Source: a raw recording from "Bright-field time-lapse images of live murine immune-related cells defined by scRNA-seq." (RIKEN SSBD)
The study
The depositors filmed single live mouse cells, then isolated each with an automated cell picker and profiled it by single-cell RNA sequencing, which gave its type. One set covers three cell lines (T cell, leukemia, hematopoietic progenitor); the other covers primary CD4+ T, CD8+ T and B cells from blood.

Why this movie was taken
It is one of many in a collection pairing label-free movies with sequencing-defined cell types, and was not chosen for any event. It shows one cell typed as leukemia line, from the three-line set, apparently imaged as a mixture (inferred from the file name). No treatment or stimulus is recorded; medium, temperature and substrate are unknown. Greyscale bright field, one focal plane, Nikon Ti2-E, 20x objective; brightness is optical contrast and depends on focus, not a reporter. 30 frames, 1 min apart, 0 to 29 min; none dropped or averaged. The field is a 32 x 32 µm crop, enlarged 4x (0.08 µm per pixel as shown; original 0.32), with fixed contrast. The crop appears re-centred on the cell in each frame, so travel across the dish cannot be read. No structures are labelled.

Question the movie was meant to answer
None is stated for this file; what can be described is whether, and how, the cell's outline, size, position within the crop and internal contrast change over 29 min.

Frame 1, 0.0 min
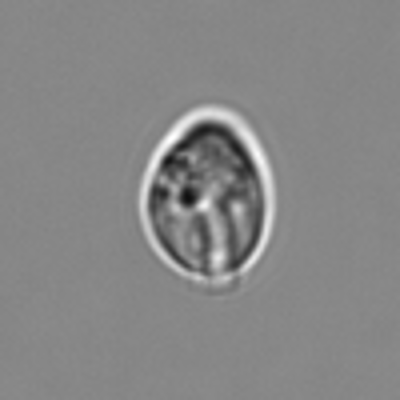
This cell, typed by sequencing as a mouse leukemia line, is intact and already polarised rather than a resting sphere. Its outline is egg-shaped, roughly 14 µm long and 11 µm wide including the bright edge, with a narrower pole and a broader one. In blood-derived cells generally, an actomyosin cortex under the membrane sets the outline: even tension rounds the cell, while local contraction or actin assembly makes it elongate, protrude or bleb. A large nucleus probably fills much of the volume, as in other leukemia cells, with organelles packed into the remaining cytoplasm, but no nuclear boundary is visible here.

Nothing is labelled, so contrast comes from refractive index and focus. Small, high-contrast bodies cluster in the middle and along one flank, probably vesicles, lipid droplets or other granules. The broader half is smoother and crossed by lengthwise bands, which could be folds or clefts in an indented nucleus, or ridges of the cell surface. At the broader pole the sharp border is interrupted and a faint, thin rim extends beyond it, perhaps a small bleb or lamella. One frame cannot say which pole leads, or whether the cell is migrating.

No stimulus is recorded, so the movie samples spontaneous behaviour: whether the cortex holds this polarity over 29 min and how the contents rearrange. Re-centring hides any travel.

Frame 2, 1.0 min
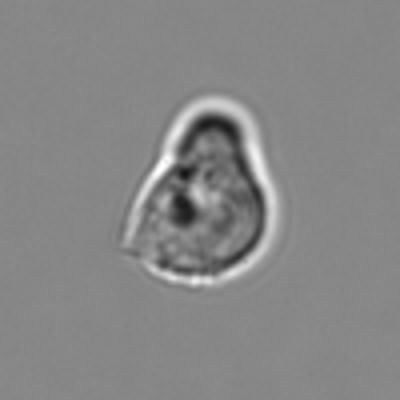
The cell deforms strongly within a minute, which points to an active cortex rather than a passive egg shape. It becomes a pear: the narrow pole is now a rounded knob about 7 µm across, set off by a sharp indentation on one flank and a gentler one opposite. The broad half widens from roughly 11 to 13 µm and draws out at one side into a thin, pointed corner where the strong edge contrast fades. Actomyosin contraction at the neck, with actin-driven spreading at the corner, would explain this and resembles the uropod and lamella of crawling leukocytes. Direction of travel is still unproven, and a partial roll of the cell could contribute.

The lengthwise bands have gone, so they were probably transient surface ridges or nuclear folds, though a roll or focus change could also hide them. Dark granules persist beside the neck and mid-body; the largest looks bigger, perhaps through crowding or defocus rather than growth.

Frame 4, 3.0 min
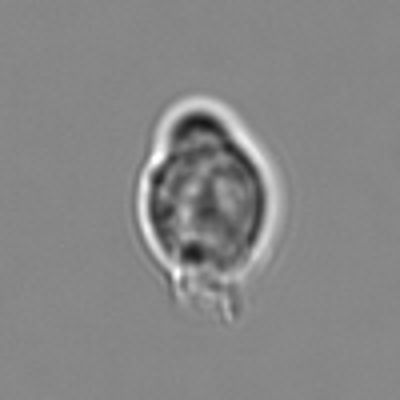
The cell reshapes its broad pole in two steps and ends with a ruffled protrusion there. By 2 min the pointed corner has retracted and the neck has relaxed, leaving a smooth teardrop with a faint, thin rim about 2 µm beyond the broad pole. By 3 min that pole carries a thin, ridged sheet reaching about 4 µm past the body, while the opposite knob and its one-sided indentation have returned. The neck thus comes and goes within a minute or two, as pulsed actomyosin contraction would produce, though rolling could also hide it.

The ridges favour an actin-rich, ruffling lamella over a smooth, pressure-driven bleb. With the knob opposite, this strengthens the front-and-uropod reading, but a sheet folding back without traction would look similar, so migration remains unproven.

A large dark body now sits at the protrusion's base. If it is the one central at 2 min, it moved about 3 µm relative to the cell, probably by cytoplasmic flow or cell rotation.

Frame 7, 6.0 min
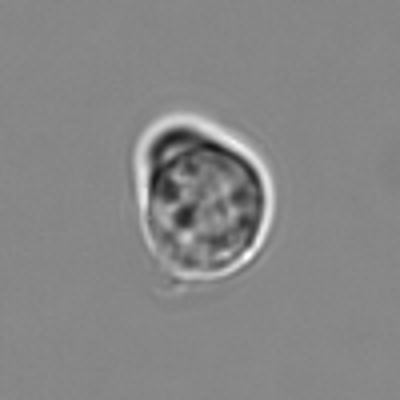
The cell withdraws its ruffled lamella, briefly spreads a different part of the broad end, then becomes more compact, so each protrusion is short-lived while the polarity beneath it persists. By 4 min the ruffles have shortened and a sharp corner juts from one flank. At 5 min both are gone, and the broad end beside the opposite flank is flattened and granular with little edge contrast, as a thin, spread region would look. By 6 min this region has been drawn into the body, leaving faint wisps at the pole, perhaps a retraction fibre or residual ruffle. The cell shortens from about 15.5 µm at 4 min to 14 µm but is still egg-shaped, with its narrow, strongly refracting pole on the same side as at the start and its thin edge opposite. Actin protrusions that fail to hold traction, pulled back by cortical contraction, would explain this; rolling could contribute.

A pale crescent and dark arc set off the narrow pole, suggesting a constricted cap, or a bleb over older cortex.

Two prominent dark bodies appear by 4 min, then several by 6 min, so my earlier 3 µm displacement of a single body is unreliable. Cytoplasmic flow, rotation and focus all remain possible.

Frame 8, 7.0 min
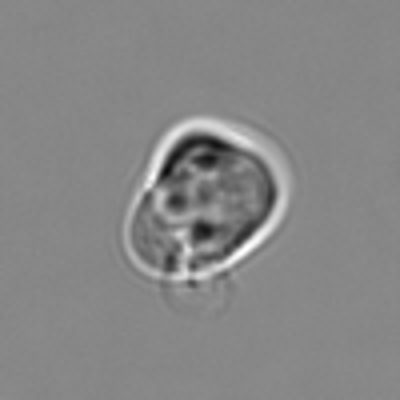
The cell pushes out a smooth, rounded lobe beside its broad end within a minute, while its narrow pole and overall axis are only modestly displaced. The lobe is about 7 µm long and 5 µm wide, set off by a sharp notch in the flank and a bright internal cleft or fold running in from the broad pole. Its weaker edge contrast and lack of large granules suggest a thin, organelle-poor bulge. That resembles a bleb, in which contraction elsewhere drives cytoplasm under a weakened or detached cortex. Blebs in other cells expand in about 10 to 30 s (PMC4632591), so one could appear fully formed between two frames here, but a smooth actin-filled pseudopod would look similar.

A very faint, rounded rim reaches about 3 µm beyond the broad pole, probably a thin lamella or another shallow bleb. The cell may therefore alternate between ruffling and blebbing at this end.

The narrow cap has broadened and its pale crescent is gone, so that constriction was transient. Three dark bodies stay in the main body, one now ringed by a pale halo, which could be a vesicle or a focus effect.

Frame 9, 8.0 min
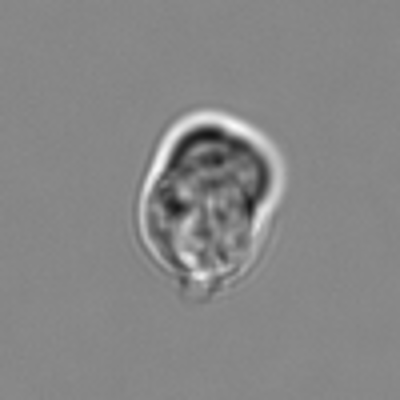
The cell absorbs its side lobe into a broader, evenly filled front half and keeps its long axis. The notch has softened to a slight bend and the internal cleft is gone, leaving an outline about 14 µm long and 11.5 µm wide. The lobe may have retracted as cortical actin rebuilt beneath it, which takes about 1 to 2 min for blebs in other cells (PMC4632591), or cytoplasm may have flowed in and merged it with the body; re-centring and possible rolling prevent a choice.

The opposite flank now has a shoulder where the thick, strongly refracting rear cap meets a low-contrast bulge with a faint outer rim. Protrusive activity has thus probably shifted across the broad end rather than stopped. The shallow rim at the pole has narrowed from about 5 to 3 µm and become a short stub, perhaps a collapsing lamella or retraction fibre.

Lengthwise streaks reappear in the broad half, favouring recurrent folding over a fixed nuclear feature. One dark body persists near the cap and another near the old notch, but the haloed appearance is lost, so the halo is weak evidence for a vesicle.

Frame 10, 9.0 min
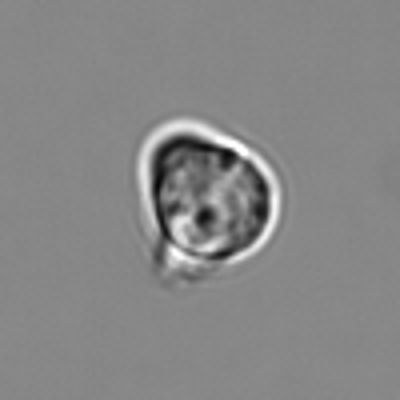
The cell makes its first clear move toward rounding, pulling its broad half into a compact body and ending an elongated state that had lasted through 8 min. Its length falls from about 14 to 13 µm while the width stays near 11.5 µm, and its projected area drops by about 8%. A strong, continuous edge replaces the low-contrast flank bulge, as expected if thin regions were drawn into a thicker body. Cortical actomyosin contraction would do this without volume loss, though a roll could also foreshorten the cell.

Rounding is incomplete: the narrow pole stays a blunt corner with one flattened flank, still roughly opposite the protrusive side, and outside the body a thin veil remains, with a dark strand about 3 µm long at one edge. The veil is wider than the stub at 8 min (about 5 against 3 µm), so that stub was probably part of a folded or renewed lamella rather than a lone retraction fibre.

The lengthwise streaks vanish again. One dark body now lies in the broad half beside a pale crescent, but its identity across frames is uncertain.

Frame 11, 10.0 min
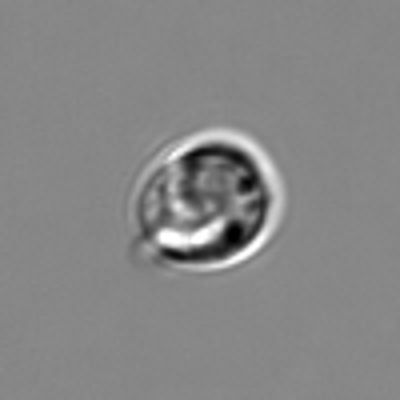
The cell stays compact but still asymmetric, and its polarity is reorganising. The body remains about 12.5 by 11 µm, while the veil shrinks to a faint tag about 2 µm long. The cell probably pulled most of this thin sheet in or folded it over the body.

The narrow pole that had marked one end of the cell from the start no longer stands out, and the strongly refracting cap has shifted roughly 50° around the outline, while the tag has moved only about 20°. A rigid in-plane turn does not explain that; shifting cortical tension with cytoplasmic flow, or an out-of-plane roll, could. The flank between tag and cap bulges softly, with weak edge contrast, perhaps a new thin protrusion.

Near the veil's former base, the pale crescent intensifies into a paired band about 6 µm long beside a dark arc, perhaps folded membrane, a cleft or a fluid-filled space. Contrast this strong suggests that part of the cell now sits at a different height, so focus probably exaggerates it. The adjacent dark body may be the earlier one displaced.

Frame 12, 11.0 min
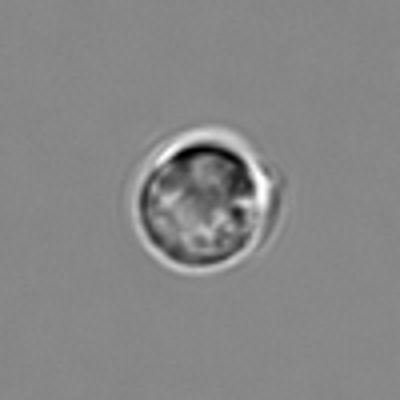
The cell completes its rounding and loses the old protrusion site, while a thin new rim appears on a different side. The body is now close to circular, about 12 µm across, as expected if cortical tension has become more even. The tag is gone, and the soft bulge beside it has become a smooth, well-defined border, so it did not develop into a protrusion.

The new rim is a low-contrast crescent about 7 µm long and 1 µm deep, outside a bright boundary. It could be a shallow bleb over older cortex or a thin lamella. It lies roughly 145° around the outline from the lost tag, while the strongly refracting cap has shifted only about 35°, so simple in-plane rotation does not carry one site to the other. An out-of-plane roll could still bring a hidden edge into view. Either way, the front-and-uropod axis that the cell held for its first nine minutes appears to be lost.

The paired band and most of its dark arc vanish within the minute, making a transient fold or cleft, or a focus effect, more likely than a lasting compartment. One smaller dark body remains near the new rim, its identity uncertain.

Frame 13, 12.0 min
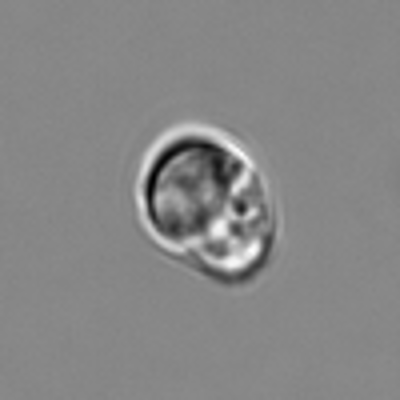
The cell breaks its rounded state within a minute and polarises again, bulging out beside the thin rim seen at 11 min. It lengthens from about 11.5 to 14 µm, with a compact, strongly refracting body at one end and a broad lobe at the other, marked off by a notch on one flank. A faint outer rim bridges that notch, perhaps a thin membrane sheet or shallow bleb. The rim at 11 min may have been the start of this protrusion, though a roll could also reveal the lobe.

Unlike the granule-poor lobe at 7 min, this one contains several granules, so organelle-bearing cytoplasm probably fills it. Cortical contraction in the compact half could drive that flow, with or without actin assembly at the front. The lobe's edge contrast is reversed, consistent with a thinner region or a different height. The smoother, mottled compact half may hold the nucleus, with organelles gathered on the protrusive side. The cap has shifted to face the lobe, supporting renewed polarity, but not proving migration.

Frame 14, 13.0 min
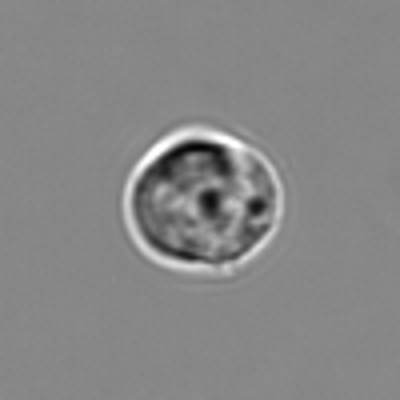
The cell merges its lobe into a single broad body, ending within a minute the strong polarity it had at 12 min. Its length falls from about 14 to 13 µm while its width grows from about 10.5 to 12 µm. The deep notch is gone and a bright border closes around the former lobe. Its projected area rises by roughly 8%, so the lobe was not simply contracted into the body; cytoplasm probably flowed between lobe and body as the cell broadened, or the lobe settled to the height of the rest. A small nick with a tag under 1 µm long is left at the lower border, perhaps a remnant fold. A roll could also foreshorten the lobe.

Merging is incomplete: a pale band still partly separates the lobe side, and a dark body there is plausibly the one seen in the lobe, so organelles may remain while the outline rounds.

A second dark body about 2 µm long now lies near the cell centre, through flow, rotation or focus. With granular texture across the formerly smooth half, my placement of the nucleus there is less secure, although organelles could lie above or below it.

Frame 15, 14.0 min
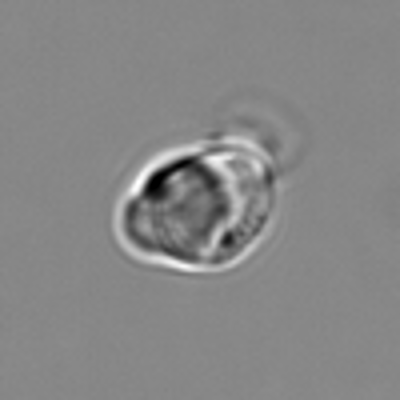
The cell repolarises within a minute along a new axis, turned by roughly 85° from that at 12 min, so this is a fresh polarity rather than a simple return of the last one. It lengthens from about 13 to 14.5 µm and narrows to about 10.5 µm. One end becomes a rounded knob 5 to 6 µm across, set off by a sharp nick on one flank and a shallow waist opposite, as cortical contraction there would produce. Beyond the other end, a very faint rounded rim reaches about 3 µm out, probably a thin lamella or shallow bleb; a roll could contribute. The new thin end overlaps the broad, weak-edged side from which the lobe grew, but its tip lies well away from the old lobe tip.

Inside, the pale band has sharpened into a continuous arc between a smooth, rounded region about 6 to 7 µm wide and a granular crescent on the protrusive side. The smooth region is plausibly the nucleus, making its placement away from the protrusion more likely again, with granules gathered in front; a cortical fold could also make the arc. The large central dark body is no longer visible, having moved or left focus, while a smaller one lies within the crescent.

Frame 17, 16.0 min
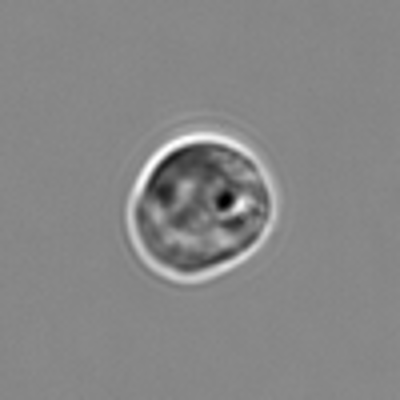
The cell rounds up again and clears its protrusion in two steps, so the polarity seen at 14 min lasts only about a minute, far less than the opening one. By 15 min the knob and waist are gone and the body is nearly circular, about 11.5 to 12 µm across. On the side where the faint rim lay, only a narrow, ridged spike remains, reaching about 2 µm out. It is probably the thin sheet collapsing and folding, which favours a lamella over a bleb. By 16 min the spike has been absorbed or has left focus, leaving a continuous edge with one flattened flank and a blunt corner.

The bright arc breaks into patches and then fades, so it was probably a transient fold, and the nuclear boundary I suggested at 14 min loses support. A dark body about 1.4 µm wide and a fainter neighbour keep nearly the same arrangement from 15 to 16 min. These are probably real organelles or inclusions, and their stability argues against a large roll during this final step.

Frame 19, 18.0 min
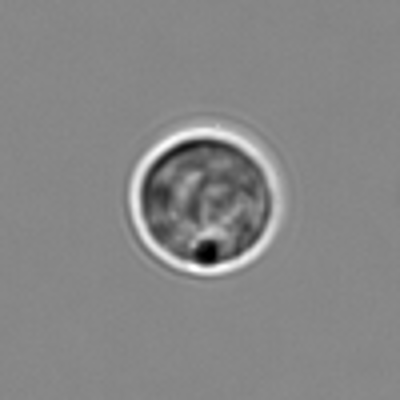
The cell relaxes into its roundest shape so far, with no protrusion visible in this focal plane, which suggests that cortical tension has become nearly even. At 17 min one flank is still flattened and slightly dented. By 18 min it has filled out to a smooth circle about 12 µm across with a strong, continuous edge, so the cell rounds without obvious shrinkage.

Inside, a dark body now lies against the cortex beside that flank. If it is the one seen at 16 min, it moved about 5 µm within a minute, then less than 1 µm in the next. A fainter dark patch near the opposite flank barely shifts, which argues against simple in-plane rotation; cytoplasmic flow or an out-of-plane roll remains possible. The body persists after the dent fills out, favouring a dense granule, droplet or vacuole over a cortical fold.

A smoother central region at 17 min, perhaps nuclear, gives way to curved bands, so nuclear position remains unresolved.

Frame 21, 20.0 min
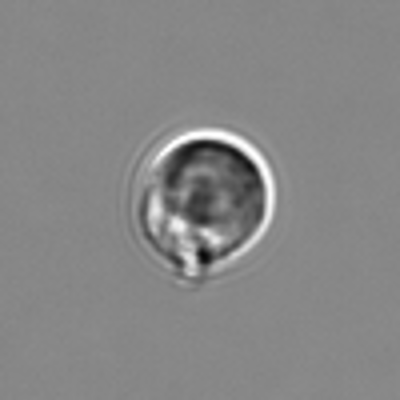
The cell holds its round state for one more minute, then breaks symmetry again, so the even cortical tension inferred at 18 min is temporary. At 19 min it is still a circle about 12 µm across. By 20 min it is about 12.5 µm long and 11 µm wide, and roughly a quarter of its border has lost the strong bright edge, as expected where cytoplasm bulges into a thinner region or one at a different height. At one end of this sector a small tip about 2 µm wide reaches roughly 1 µm out. Local cortical weakening with a shallow bleb, or new actin assembly, could produce this; a roll or tilt could contribute.

The dark body by the cortex shifts only about 1.5 µm and back, if it is the same one, and ends beside the tip. It looks smaller, perhaps through defocus. High-contrast cytoplasm gathers on this side while the opposite half is smoother, again suggesting organelles toward the protrusion, though the nucleus remains unidentified.

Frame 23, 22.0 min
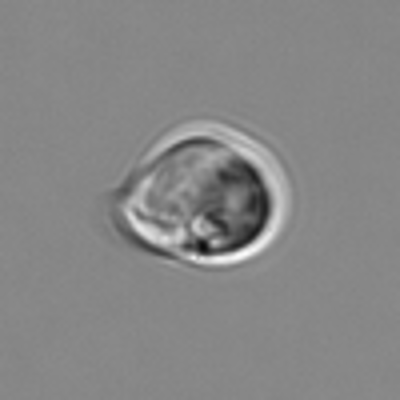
The cell rounds up for about a minute, then polarises again along a new axis. By 21 min the weak-edged bulge has been drawn into a circle about 11.5 µm across and the 20 min tip is gone. A spike about 2 µm long now stands near the other end of that former weak sector. It is probably an actin-supported projection, folded sheet remnant or retraction fibre; a roll could also reveal it.

By 22 min the cell is a teardrop about 14 by 11.5 µm, its pointed pole between the two earlier sites. Protrusion thus seems to return to one broad region without a fixed tip, perhaps where the cortex is weaker. The doubled border around the blunt end and upper flank could be a shallow bleb, an overlapping edge or a tilt.

A dark body is indistinct at 21 min but reappears near its earlier position, favouring a focus change if it is the same one. The pointed half is mostly fine-textured, with coarse granules along one flank, weakening my 20 min link between organelles and protrusion.

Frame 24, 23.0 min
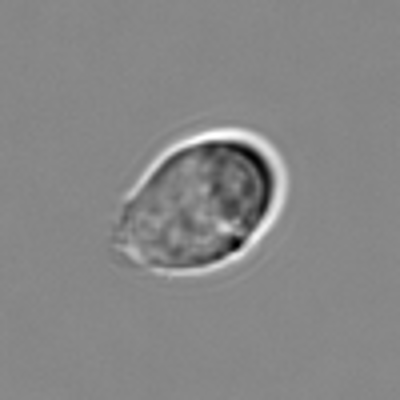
The cell keeps its elongated polarity and converts the pointed pole into a broader, ruffled front. Its length stays near 14 µm and its width changes little, from about 11.5 to 11 µm. The point becomes a blunt pole about 5 µm wide that lacks the strong border seen elsewhere and carries short ridges reaching about 1 µm out. Actin assembly across a thin, folded edge would explain this better than a smooth bleb, though a retracting sheet could look similar.

The long axis turns by roughly 40°, and the protrusive pole itself by about 20°. The dark body near the cortex, if it is the same one, moves about 3 µm, or some 35°, the same way around the cell, so partial in-plane rotation is plausible, with cytoplasmic flow or cortical reshaping adding to it.

The doubled border resolves into one continuous edge around the blunt end and the bright patches along the flank disappear, so they were probably transient overlaps, folds or effects of tilt. Fine mottling now fills the protrusive half. A thin arc and several dark spots lie in the opposite half, but they do not securely mark the nucleus.

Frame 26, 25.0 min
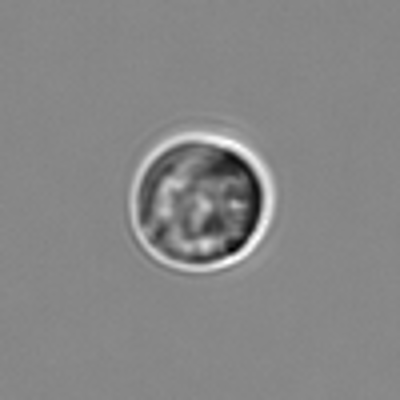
The cell pulls in its ruffled front and becomes round, so this polarity also lasts only a few minutes. Most of the change occurs by 24 min, when its length has fallen from about 14 to 12 µm and the front is reduced to a tag about 1 µm long, with a bright patch just inside. By 25 min the tag is gone and a strong, continuous edge surrounds a near-circle about 11.5 µm across. Cortical contraction probably drew the thin sheet inward while the body thickened, so the smaller outline need not mean lost volume.

The dark body by the cortex and a second, more central one keep nearly the same arrangement from 24 to 25 min. If these are the same bodies, front retraction explains the final rounding better than a large roll.

The bright patch gives way to a curved band near the former front, perhaps folded membrane or displaced cytoplasm, though focus could contribute. No nuclear boundary is clear.

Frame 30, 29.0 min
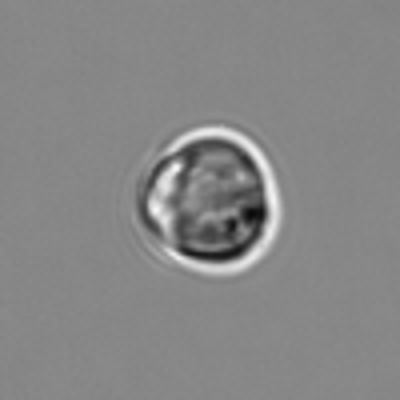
The cell goes through two more brief symmetry-breaking episodes and ends the movie asymmetric but hardly elongated. At 26 min almost half its border loses the strong edge, on the side that held the curved band, as a shallow, thinner bulge would look. By 27 min a continuous edge has returned, and through 28 min the cell is compact, with one flank flattened. By 29 min a smooth bulge about 8 µm wide occupies part of the former weak-edged side, with a shoulder at each end and a bright band inside. It barely alters the overall outline, which stays near 12 by 11.5 µm.

Its smooth shape favours a shallow bleb over a ruffling lamella: contraction elsewhere may push cytoplasm under weakened cortex. The bright band could be that thinner cytoplasm or an optical edge, and a roll could contribute. The coarsest dark bodies lie opposite the bulge, further weakening my 20 min link between organelles and protrusion.

Across 29 min the cell neither divides nor visibly breaks down. It held one front-rear axis for about its first nine minutes, then lost it and only restarted short-lived protrusions on changing sides. Its projected area fell from about 135 to 113 µm² over the movie, mostly around 9 min, as rounding of an elongated or flattened cell would produce without volume loss. Its cortex stays active without stable polarity; migration remains unproven.

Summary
This leukemia-line cell behaves like a soft body under an active cortex, and it changes its behaviour partway through. For about the first nine minutes it keeps one front-rear axis while protrusions come and go at the same broad end. It then loses that axis and alternates between near-round states and brief protrusions on changing sides. Actomyosin contraction, actin assembly and local cortical weakening probably drive this, but none was labelled, and rolling could contribute.

The cell starts egg-shaped, forms a neck and knob by 1 min, and carries a ruffled sheet by 3 min. It stays elongated through 8 min, with a smooth side lobe at 7 min that merges by 8 min. It becomes compact at 9 min, loses its narrow pole at 10 min and is round at 11 min. It bulges on a different side at 12 min and elongates again at 14 min along an axis turned by roughly 85°. Its longest calm spell is about 16 to 19 min. A weak-edged bulge follows at 20 min, then a teardrop with a ruffled front at 22 to 23 min, rounding by 25 min, a weak-edged side at 26 min and a shallow bulge at 29 min. Granules rearrange throughout, without visible division or breakdown.

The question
The file states no question. The movie clearly shows that outline and internal contrast change; it answers for size and position only partly or not at all.

- Outline: it is elongated throughout 0 to 8 min (14 to 16 µm long, about 1.25 to 1.4 times longer than wide). Afterwards it is mostly a near-circle about 12 µm across (11, 15, 18, 25 min), with short elongated episodes at 12, 14 and 22 to 23 min.
- Size: projected area falls by about 16%, from roughly 135 µm² in the first nine minutes to 113 µm² in the last ten. Rounding can explain this, so it is not evidence of lost volume; one focal plane cannot give volume, and thin protrusions fade from view.
- Internal contrast: bands, folds and granules change by the minute (compare 0, 12, 20, 29 min), mixing real movement with focus, height and rolling.
- Position: re-centring prevents any reading of travel, so migration is unresolved.

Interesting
1. From one lasting axis to short, shifting ones. The narrow, thick pole stays on one side for nine minutes, with the thin edge roughly opposite; later polarities last one to three minutes. I am confident of the change, but not of its cause. Three other leukemia-typed cells from the collection range from staying round, through repeated ruffling and rounding, to keeping a knob and ruffled front almost throughout, so this cell may switch between states that its line can adopt. In T cells, microtubule loss destabilises the uropod and lamellipodium and promotes blebbing through RhoA/ROCK (PMC2808253); whether anything similar happens here is a guess. Test: image uncropped fields every few seconds with microtubule and myosin II reporters, on adhesive and non-adhesive surfaces, with and without ROCK inhibition.

2. Two kinds of protrusion. Ridged sheets (3, 23 min) and smooth lobes (7 min, perhaps 29 min) suggest switching between actin-driven ruffling and blebbing. Confidence is moderate for the shapes, low for the mechanism. Blebs elsewhere expand in 10 to 30 s and retract in 1 to 2 min (PMC4632591), so one-minute sampling misses their growth. Test: fast 3D imaging of an F-actin reporter with a membrane marker; a new bleb should initially lack cortical actin. Arp2/3 inhibition should reduce ruffles and may increase blebs, as Arp3 knockdown does in T cells (PMC7028084).

3. No fixed organelle side. Granules fill the lobe at 12 min, whereas the coarsest lie opposite the bulge at 29 min. In migrating T cells, endo-lysosomes gather at the uropod (PMC13503823), so mobile granules would fit unstable polarity, but their identity is unknown and rolling keeps confidence low. Test: track nucleus, centrosome and lysosomes in 3D, with surface beads to measure rolling.

